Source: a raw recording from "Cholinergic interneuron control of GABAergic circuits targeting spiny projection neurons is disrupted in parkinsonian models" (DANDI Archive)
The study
The authors ask how striatal cholinergic interneurons, which release acetylcholine, act through GABAergic interneurons on spiny projection neurons, and compare control mice with mouse models of Parkinson's disease.

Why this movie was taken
It is one of many repeated trials, collected to measure electrically evoked acetylcholine release in control and model mice; it was not chosen for what it shows. This is a control C57BL/6 male (mouse 3 of its group, slice 2, field 5, trial 1), in a live 280 µm sagittal slice. GRAB-ACh3.0, a membrane sensor, brightens when it binds extracellular acetylcholine. Two-photon imaging, 920 nm. Left: fluorescence, fixed contrast. Right: dF/F against the 3 s before the pulse, from -20% (black) to +150% (white). The field is a disc 50 µm across; black corners and central dot are unscanned. The clip has 188 frames over 0 to 9.607 s, about 0.05 s apart, with no printed clock. A single electrical pulse, from a bipolar electrode outside the field, is logged at 4.95 s. Frames are smoothed in space and over three frames in time, blurring fast or fine changes; fine flicker is photon noise. Motion and bleaching are uncorrected. No cells are labelled.

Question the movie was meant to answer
Does the sensor signal change around a single electrical pulse, and if so when, where and for how long?

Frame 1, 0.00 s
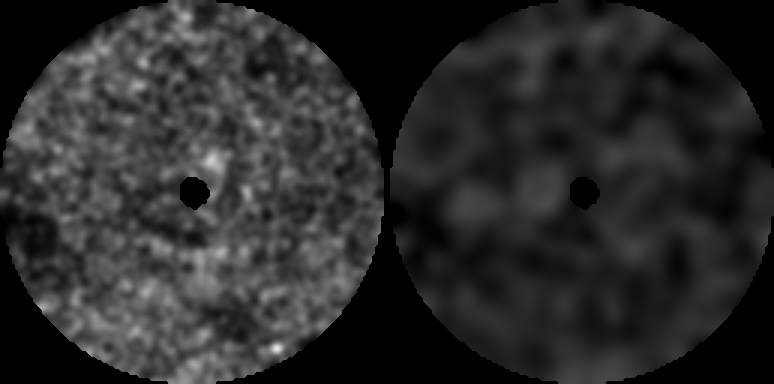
The striatal neuropil here is at rest, with extracellular acetylcholine near its pre-pulse level: GRAB-ACh3.0 sits close to zero dF/F across the disc, and its faint patchiness is no more than photon noise would give. The sensor outlines a dense felt of membrane, probably the fine dendrites and axons of whichever cells express it. The few dim pockets near the edges are probably cell bodies, vessels or fibre bundles with little sensor, though nothing here identifies them.

Cholinergic interneurons are only about 1–2% of striatal neurons, but their axons branch so densely that a field this small should contain many release sites even with no cholinergic soma in it. In slices these cells often fire spontaneously at a few hertz, and acetylcholinesterase quickly breaks down what they release. A resting sensor therefore probably reflects low tone rather than none, and dF/F cannot give its absolute level. Released acetylcholine acts on muscarinic receptors and on nicotinic receptors, including those on GABAergic interneurons that inhibit spiny projection neurons.

The coming pulse should depolarise local axons together, testing how much acetylcholine this control tissue releases and how fast it is cleared. The sensor's own binding and unbinding will shape the time course.

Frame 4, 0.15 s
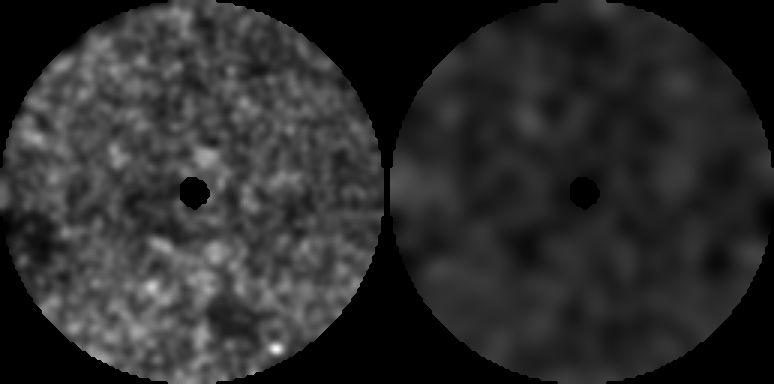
The striatal tissue stays at rest: over these 150 ms extracellular acetylcholine shows no detectable rise or fall, and GRAB-ACh3.0 remains near zero dF/F throughout the field. The weak patches beside the centre at the start fade within a frame or two and others appear elsewhere, including at the edge, so they are no larger than the flicker and cannot be read as release sites. The sensor-poor pockets keep their places, as expected of fixed anatomy rather than changing transmitter.

A cholinergic interneuron firing at a few hertz would often fire no spike, or just one, in such a short window. Quiet here is therefore compatible with ongoing spontaneous firing: single-axon release could be too small, too local or too quickly hydrolysed to stand out after smoothing. It shows only that no large, synchronous release occurred, which is the baseline the evoked response needs.

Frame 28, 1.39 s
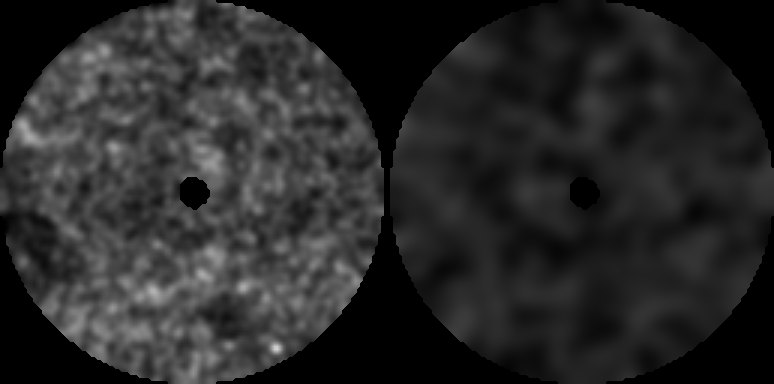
Extracellular acetylcholine in this patch of striatum stays near its resting level for another 1.2 s: GRAB-ACh3.0 shows no abrupt or field-wide rise, and its weak patches do not persist at any one site. The sensor-poor pockets and the small bright spot near the margin hold their places, so the same neuropil remains in view.

The longer window makes the quiet more informative. A cholinergic interneuron firing at a few hertz would probably spike several times in it, yet nothing here rises like a synchronous burst, whose signal should outlast a few frames given the sensor's unbinding. Release from scattered, unsynchronised axons, quickly hydrolysed by acetylcholinesterase, probably averages into a steady tone below detection, though silent axons would look the same. Beneath the flicker the whole field dims slowly, from about 5% to 2% above the baseline used for dF/F. So smooth and shared a fall probably reflects sensor bleaching, though a gradual loss of tone cannot be excluded.

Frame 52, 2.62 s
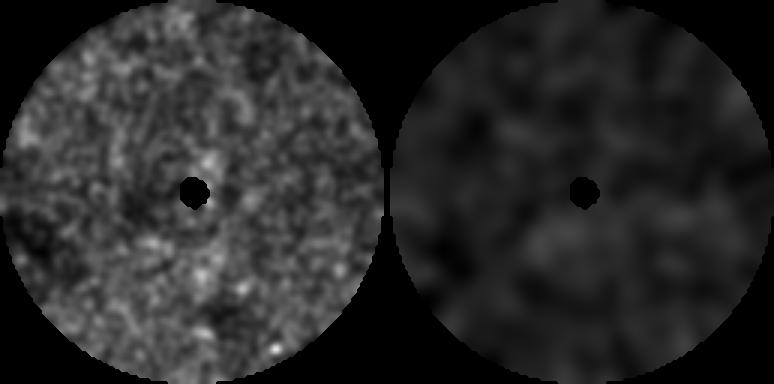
The striatal neuropil remains at rest: extracellular acetylcholine shows no sustained or coordinated rise over this further 1.2 s. A faint rise in GRAB-ACh3.0 signal beside the centre at the end is no stronger than patches that came and went elsewhere, so it cannot be called a release event. The sensor-poor pockets and bright marginal spot stay put.

From about 1.95 s this interval lies inside the baseline window, so an average dF/F near zero is partly built into the calculation. The useful evidence is that the signal does not step on entering that window, only continuing its slow fall of about 1% per second, and that no field-wide transient appears within it. Local cholinergic axons are therefore probably firing asynchronously, or little, with hydrolysis keeping pace with release. In a slice, many of the cortical and thalamic inputs that could synchronise these interneurons are cut, which may help keep them uncoordinated.

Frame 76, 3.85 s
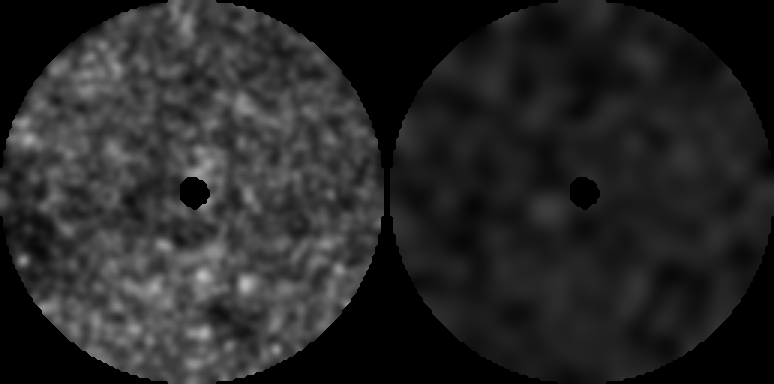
Extracellular acetylcholine in this striatal patch still shows no detectable change, 1.1 s before the pulse. The faint GRAB-ACh3.0 rise beside the centre at 2.62 s is gone by the next sampled moment, about 0.2 s later, and the similar weak spot there now is equally isolated, so neither supports local release. The sensor-poor pockets stay in place. The small marginal bright spot looks dimmer at the end, but one frame cannot separate noise or a slight focus shift from a real change.

This quiet matters for what comes next. Cholinergic terminals carry muscarinic M2/M4 autoreceptors that, in other striatal work, suppress further release after acetylcholine rises. With no recent large release visible, that feedback is probably near its tonic level and the terminals' vesicle supply little depleted, so the pulse should probe release in a resting state. The sensor reports neither autoreceptor activity nor vesicle supply directly.

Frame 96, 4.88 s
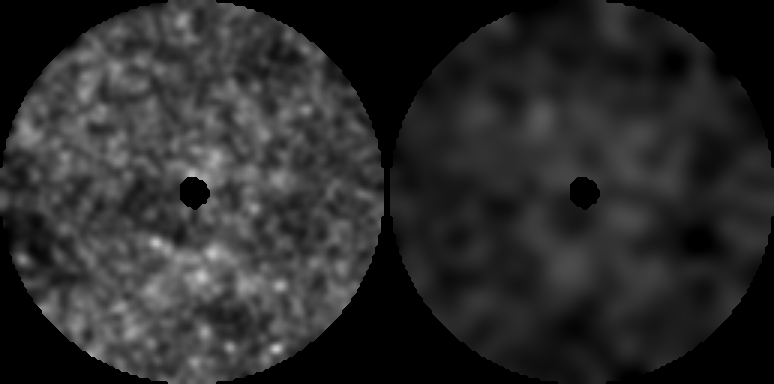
Extracellular acetylcholine stays near its resting level until at least 4.83 s. At 4.88 s GRAB-ACh3.0 then rises weakly, by about 10–15%, within roughly 15 µm of the centre and not at all toward the margin, more broadly than the isolated patches seen before. This is probably the first trace of evoked release rather than activity before the pulse: three-frame smoothing can mix in the next scan, which would span the logged pulse at 4.95 s. Because parts of each scan are acquired at different moments, a centre visited late in the scan would show the response first, so its lead need not mark where release began.

If it is the onset, the pulse has probably triggered spikes in many cholinergic axons at once, opening calcium channels at their terminals and fusing vesicles within milliseconds. Synchronous release could briefly outpace acetylcholinesterase, whereas scattered firing did not. The marginal spot brightens again at 4.01–4.37 s, so its earlier dimming was not a lasting loss of signal.

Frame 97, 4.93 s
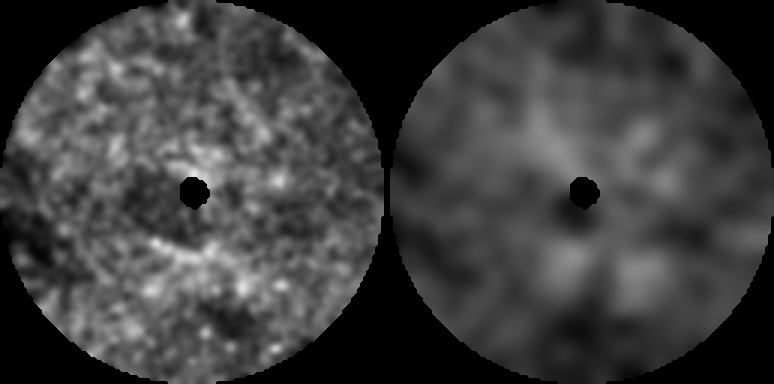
Acetylcholine is now rising across most of this striatal patch, as GRAB-ACh3.0 climbs to about 28% dF/F on average: roughly 45% in the tissue around the centre but only about 17% at the margin. This strengthens the reading of 4.88 s as the first trace of evoked release. The label still precedes the 4.95 s pulse, but this scan probably spans it, and three-frame smoothing carries in later signal. The centre leads the margin by about 50 ms, the length of one scan, and other fields in this study show the same order, so it most likely reflects when each part was scanned.

Such a rapid, widespread rise suggests that many cholinergic release sites fired together. Acetylcholine from one site would probably diffuse only about 10 µm in 50 ms, while acetylcholinesterase destroys it. The patches may reflect uneven release or sensor-bearing membrane, but noise prevents calling them release sites.

A sensor-poor pocket beside the centre partly stays dark in dF/F while a thin strip of membrane along its border brightens. It could be a cell body, with the sensor responding in the surrounding neuropil, though its identity is unproven.

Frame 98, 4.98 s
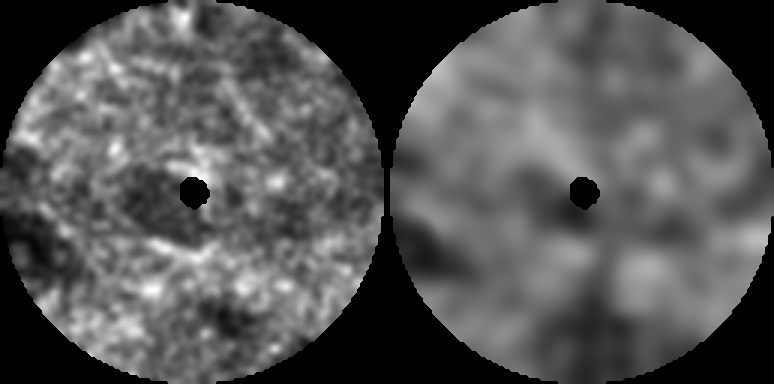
Extracellular acetylcholine has risen further across nearly the whole patch: in this first frame labelled after the pulse, GRAB-ACh3.0 roughly doubles, to about 54% dF/F on average and 45–65% over much of the neuropil. The outer neuropil, which lagged at 4.93 s, has largely caught up with the tissue around the centre. A lag of about one scan is what the scanning order would produce, so it is not evidence of a travelling wave; near-synchronous release from many axons remains the simpler reading.

Vesicle fusion after one spike probably lasts only milliseconds. The continued climb therefore probably reflects sensor binding, which takes tens of milliseconds or more, plus temporal smoothing, rather than ongoing release.

The sensor-poor pockets respond much less: fluorescence rises by about a quarter or less beside the centre and in the lower field, and hardly at all in the marginal pocket. Their dim signal is probably mostly background rather than sensor facing acetylcholine, consistent with cell bodies, vessels or fibre bundles. Some tissue of ordinary brightness beyond the lower pocket also responds weakly, so low sensor is not the only source of unevenness.

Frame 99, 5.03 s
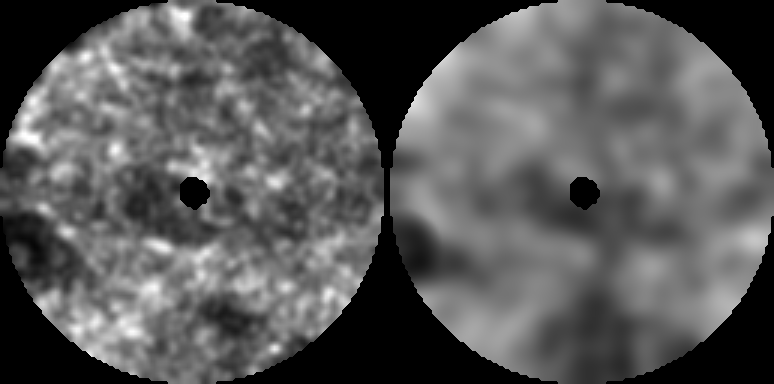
The evoked acetylcholine signal is at its crest. GRAB-ACh3.0 averages about 58% dF/F, only slightly above 4.98 s, and lies at 45–70% over much of the neuropil. The crest is not simultaneous in the record: tissue around the centre is already falling, from about 59% to 52%, while the margin still rises, from about 52% to 63%. Because the centre also rose about one scan earlier, scan timing probably explains both. Adjacent smoothed frames share scans, so the bright patch that persists beside the centre is weak evidence for a release hotspot.

The flat top is therefore probably a brief peak broadened by temporal smoothing, and need not mean that release continues. Acetylcholinesterase is probably already lowering free transmitter, while acetylcholine still bound to the sensor holds the signal up. Nicotinic receptors on GABAergic interneurons, which respond within milliseconds, could already have been activated, though nothing here reports that.

The sensor-poor pockets beside the centre, at the margin and in the lower field still respond weakly, which supports a lasting anatomical difference.

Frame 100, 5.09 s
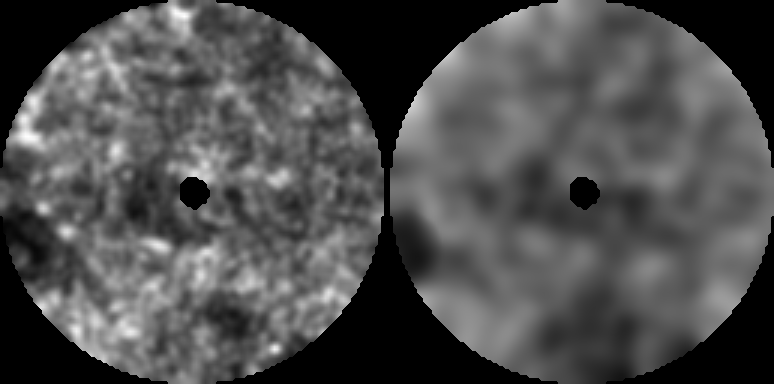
The evoked acetylcholine signal has passed its peak and begun to fall, about 0.14 s after the pulse. GRAB-ACh3.0 slips from about 58% to 45% dF/F on average, so the levelling at 5.03 s was a brief crest rather than a lasting plateau. The dimming is broad, which favours clearance throughout the tissue over the fading of one local source. The margin stays brighter than the tissue around the centre, about 52% against 39%, but that is what the centre showed one scan earlier, so the margin is most simply being seen at an earlier stage of the same decay.

Release has probably ended, and acetylcholinesterase is hydrolysing what remains to choline and acetate. Because release was widespread, diffusion within this patch can do little to lower the average. In other slice work, inhibiting that enzyme prolonged this sensor's response to a single pulse without changing its peak (PMC13449880), so hydrolysis can shape the fall as well as sensor unbinding. Free transmitter has probably fallen further than this modest drop suggests. Darker areas around the centre stand out more, but one step cannot show faster clearance there.

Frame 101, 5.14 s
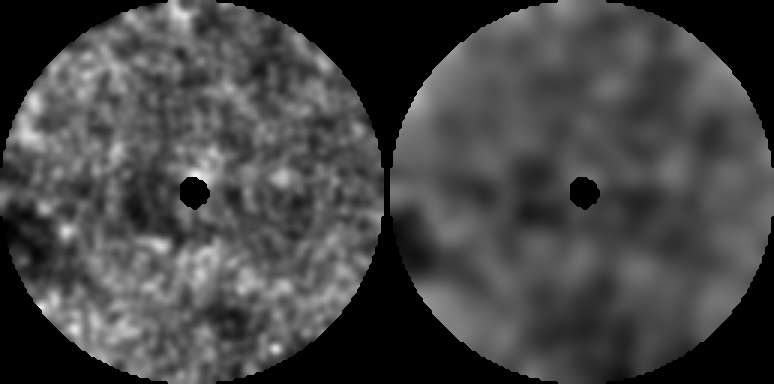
Acetylcholine is still being cleared across the patch about 0.19 s after the pulse. GRAB-ACh3.0 falls from about 45% to 33% dF/F on average, a second step down that confirms the decline first seen at 5.09 s. The dimming reaches most of the disc, and patches that remain relatively bright below the centre are weaker too, so no site clearly sustains release against the general fall.

A drop this steep, with no visible rebound, fits one brief volley of release better than prolonged firing of cholinergic axons. The pace probably reflects both removal of free transmitter by acetylcholinesterase and acetylcholine leaving the sensor, so it sets only a slow limit on true clearance. The neuropil is still above baseline almost everywhere. Muscarinic autoreceptors could now be restraining terminals, but this signal cannot show that.

Low-signal areas on both sides of the centre persist, although faster clearance there cannot be separated from a smaller initial response or noise.

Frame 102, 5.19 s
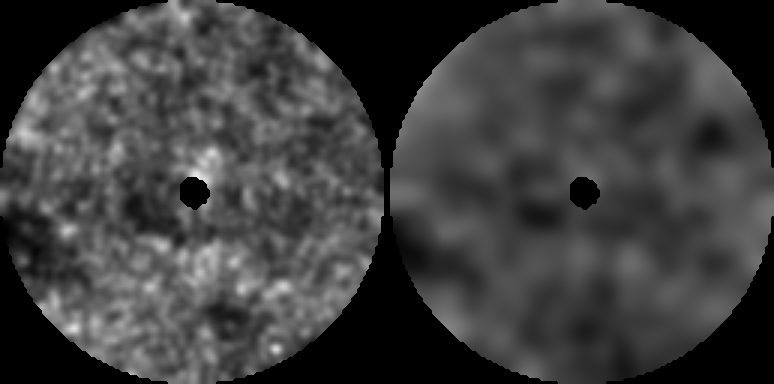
The striatal patch is still clearing its evoked acetylcholine about 0.24 s after the pulse. GRAB-ACh3.0 eases from about 33% to 26% dF/F on average, a smaller step than the previous two but still about a fifth of what was left. A shrinking step of nearly constant proportion is what first-order decay would give, as sensor molecules release acetylcholine and fewer remain occupied, although smoothing and noise limit how well so few frames fix a rate. Much of the free transmitter has probably already been hydrolysed, so the lingering signal may largely report sensor unbinding.

The decline remains shared across the tissue, with no hotspot left behind. The sensor-poor marginal pocket is near or slightly below zero dF/F, and low signal now extends from it into adjoining neuropil. With so little baseline fluorescence there, noise or slight movement could produce this, so it is not evidence of faster local hydrolysis.

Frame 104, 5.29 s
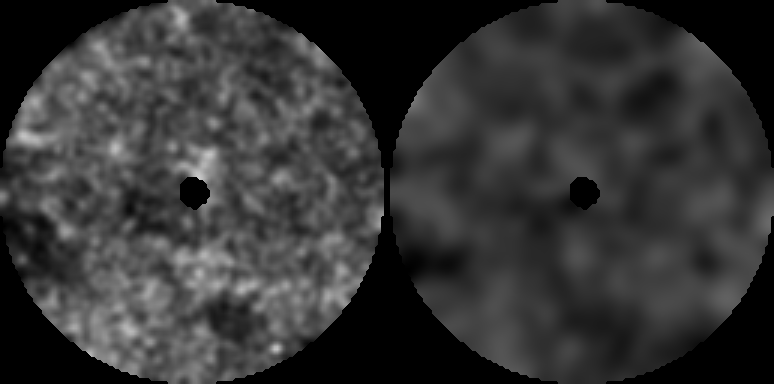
Acetylcholine continues to unbind from the sensor across the striatal patch about 0.34 s after the pulse. GRAB-ACh3.0 falls from about 26% to 16% dF/F on average, taking two scans to lose less than one early step removed, yet each scan still removes about a fifth of what remains. The steps therefore shrink without the underlying decay slowing: since 5.09 s the signal has halved about every 0.15 s, as expected if occupied sensors empty with little new acetylcholine to refill them. Free transmitter is therefore probably well on its way to its resting level, though the neuropil has not fully returned to baseline.

The low spots do not behave like local clearance sites: one near the margin weakens while another, between it and the upper edge, deepens, which noise on a shrinking signal could produce. The sensor-poor marginal pocket stays low, as before. No second rise appears, so there is no sign of a synchronous rebound volley from cholinergic axons so far.

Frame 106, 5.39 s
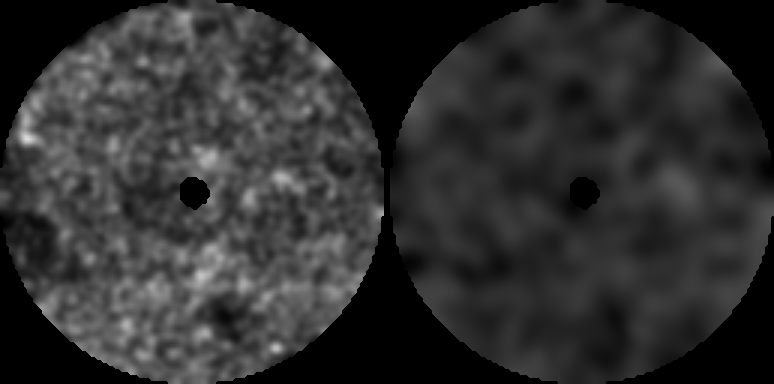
The evoked acetylcholine signal has nearly run its course, about 0.44 s after the pulse. GRAB-ACh3.0 drops from roughly 10–30% to about 0–20% dF/F over most of the neuropil, dimming through both scans and on all sides of the centre. This continues the decaying tail expected as the last occupied sensors lose acetylcholine, with acetylcholinesterase probably leaving little free transmitter to rebind.

One small patch of neuropil to one side of the centre stands out against the fall at 5.34 and 5.39 s, and the sensor's raw fluorescence is also brighter there. It could be a small spontaneous release from a local cholinergic axon, but smoothing makes these frames share scans, so one noisy scan could produce both. The low spot between the margin and the upper edge has faded while others appear elsewhere, which supports noise over local clearance. Near-baseline signal does not mean that downstream effects have ended: muscarinic signalling, for instance, can outlast the transmitter.

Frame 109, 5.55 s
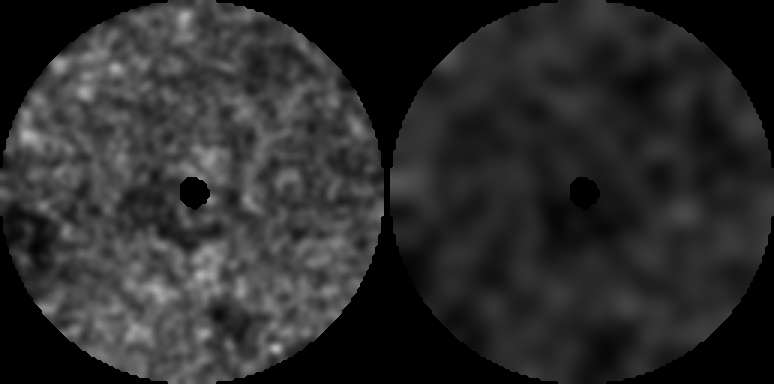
Extracellular acetylcholine in this patch is approaching its resting level about 0.6 s after the pulse. GRAB-ACh3.0 eases from roughly 0–20% to about -5 to 15% dF/F over most of the neuropil, a much smaller change than the earlier steps, so most sensor molecules occupied during the response have probably released their acetylcholine. Averaged over the field, though, the signal still stands about 6 percentage points above its level just before the pulse, roughly a tenth of the peak, so a residue remains beneath the local noise.

The small patch that stood out at 5.39 s spreads thin by 5.45 s and is gone at its original site by 5.50 s; the weak spot at 5.55 s lies nearby but not in the same place. This favours noise over a sustained local release, though a brief one is not excluded. Neuropil just below the centre dips slightly under baseline at 5.50 and 5.55 s, with dimmer raw fluorescence. Autoreceptors suppressing tonic release could lower the signal, but so local a dip more probably reflects noise or slight movement of the dim pocket there.

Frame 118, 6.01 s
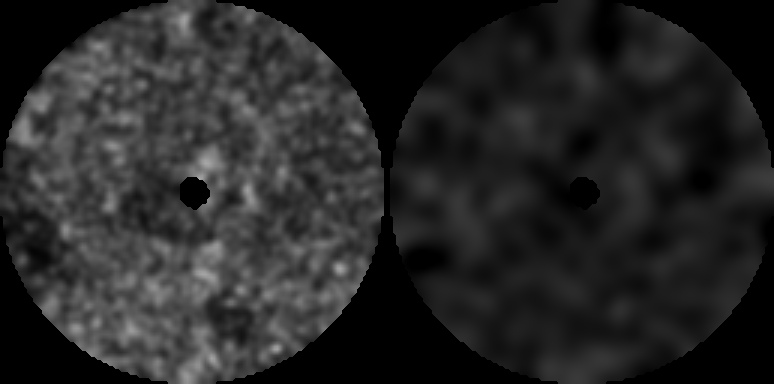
The striatal patch has finished clearing its evoked acetylcholine. Between about 0.6 and 1.06 s after the pulse, GRAB-ACh3.0 loses its last 6 percentage points and settles around zero dF/F, roughly -10 to 10%, matching its level just before the pulse. Most of that residue has gone by 5.86 s, about 0.9 s after the pulse, so a small fraction of occupied sensor was probably still emptying until then.

The dip just below the centre disappears by 5.65 s, which supports noise or slight movement there over local autoreceptor suppression. Other dark and bright spots shift between frames, and none persists as a release or clearance site.

No second field-wide rise follows. In vivo, cholinergic interneurons often pause after a synchronous burst, and a pause or autoreceptor feedback here could push tonic acetylcholine below its earlier level. Any undershoot in these frames is too small to separate from noise or bleaching, so neither can be inferred.

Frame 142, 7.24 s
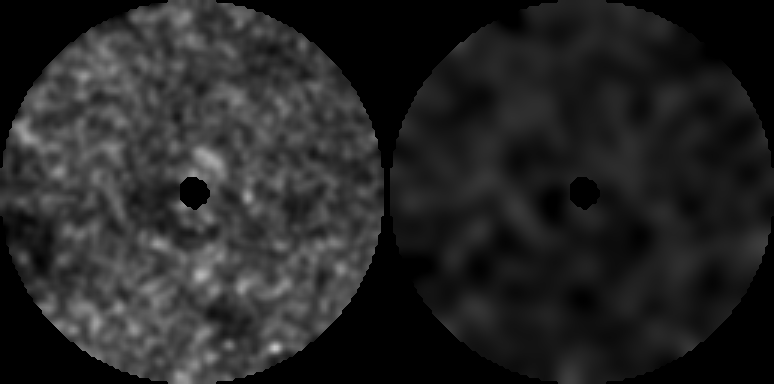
Extracellular acetylcholine in this striatal patch stays at rest from about 1.06 to 2.3 s after the pulse, as far as the sensor can tell. GRAB-ACh3.0 remains near zero dF/F, with weak spots that change place between frames. The sensor-poor pockets and the bright marginal spot keep their positions, so this is the same tissue recovered, not a new field drifting into view.

The continued quiet means the single pulse left no visible lasting rise in acetylcholine and set off no second synchronous volley. Cholinergic interneurons can rebound after a pause, and in slices their nicotinic drive onto GABAergic interneurons can feed inhibition back onto them (PMC7547109). Either could reshape firing here, but uncoordinated or small changes would be lost in the noise. A rebound even a tenth the size of the evoked response would have stood out, because the field average never strays more than about 2–3 percentage points from its course; only something smaller, or confined to a few micrometres, could have been missed.

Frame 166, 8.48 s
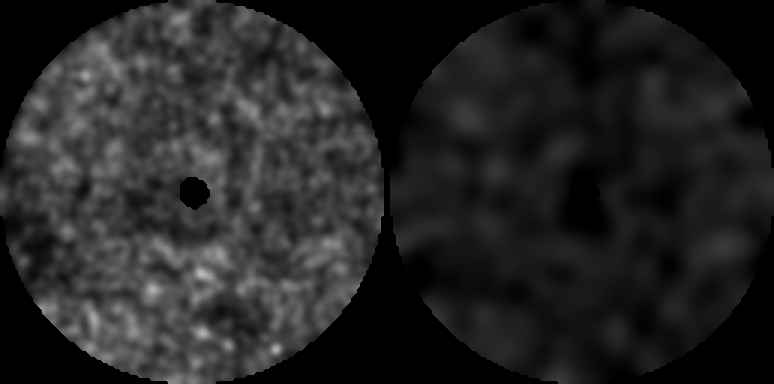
Extracellular acetylcholine in this striatal patch remains at rest from about 2.3 to 3.5 s after the pulse: GRAB-ACh3.0 stays near zero dF/F, with no field-wide rise or sustained dip. At 8.48 s the signal drops below baseline beside and just below the centre, where raw fluorescence also looks dim. It was not there 0.2 s earlier, so noise or slight movement of the sensor-poor pocket is likelier than a local fall in acetylcholine.

The pulse probably also released dopamine, directly and through nicotinic receptors on dopamine axons. In other slice work, dopamine acting on D2 receptors slows or pauses cholinergic interneurons for up to about a second. Any such pause, or a slower modulatory effect, left no lasting change detectable here. Because resting tone is already low for this sensor, even a complete pause might lower fluorescence very little, so the flat signal does not show that firing was unaffected.

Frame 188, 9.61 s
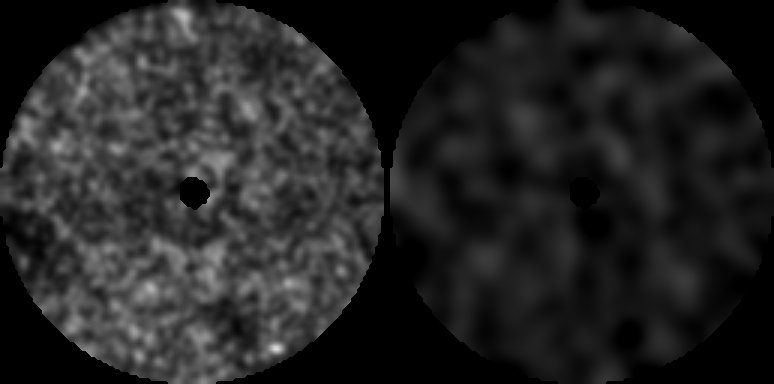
Extracellular acetylcholine in this striatal patch stays at rest to the end of the clip, 4.66 s after the pulse: GRAB-ACh3.0 remains a few percent below zero dF/F, continuing the slow fall present before the pulse, with no late field-wide rise or sustained dip. The dip beside and below the centre is gone by 8.63 s. A small spot beside the centre then flashes to about 36% at 8.73 s, the strongest local rise outside the response, but vanishes within two frames, as one noisy scan spread by smoothing would. Released acetylcholine should have faded over several scans, as the evoked signal did. Coarser mottling at 9.61 s probably reflects fewer scans to average at the clip's end.

Across the trial, one pulse drew a single transient from almost all the sensor-bearing neuropil, cresting within about 0.1 s and nine-tenths gone by 0.6 s. This fits one synchronous volley from many cholinergic axons, then rapid hydrolysis and slower sensor unbinding. The return to baseline suggests tonic release was not lastingly altered, but cannot show whether terminals could release as much again, nor how GABAergic interneurons or spiny projection neurons responded.

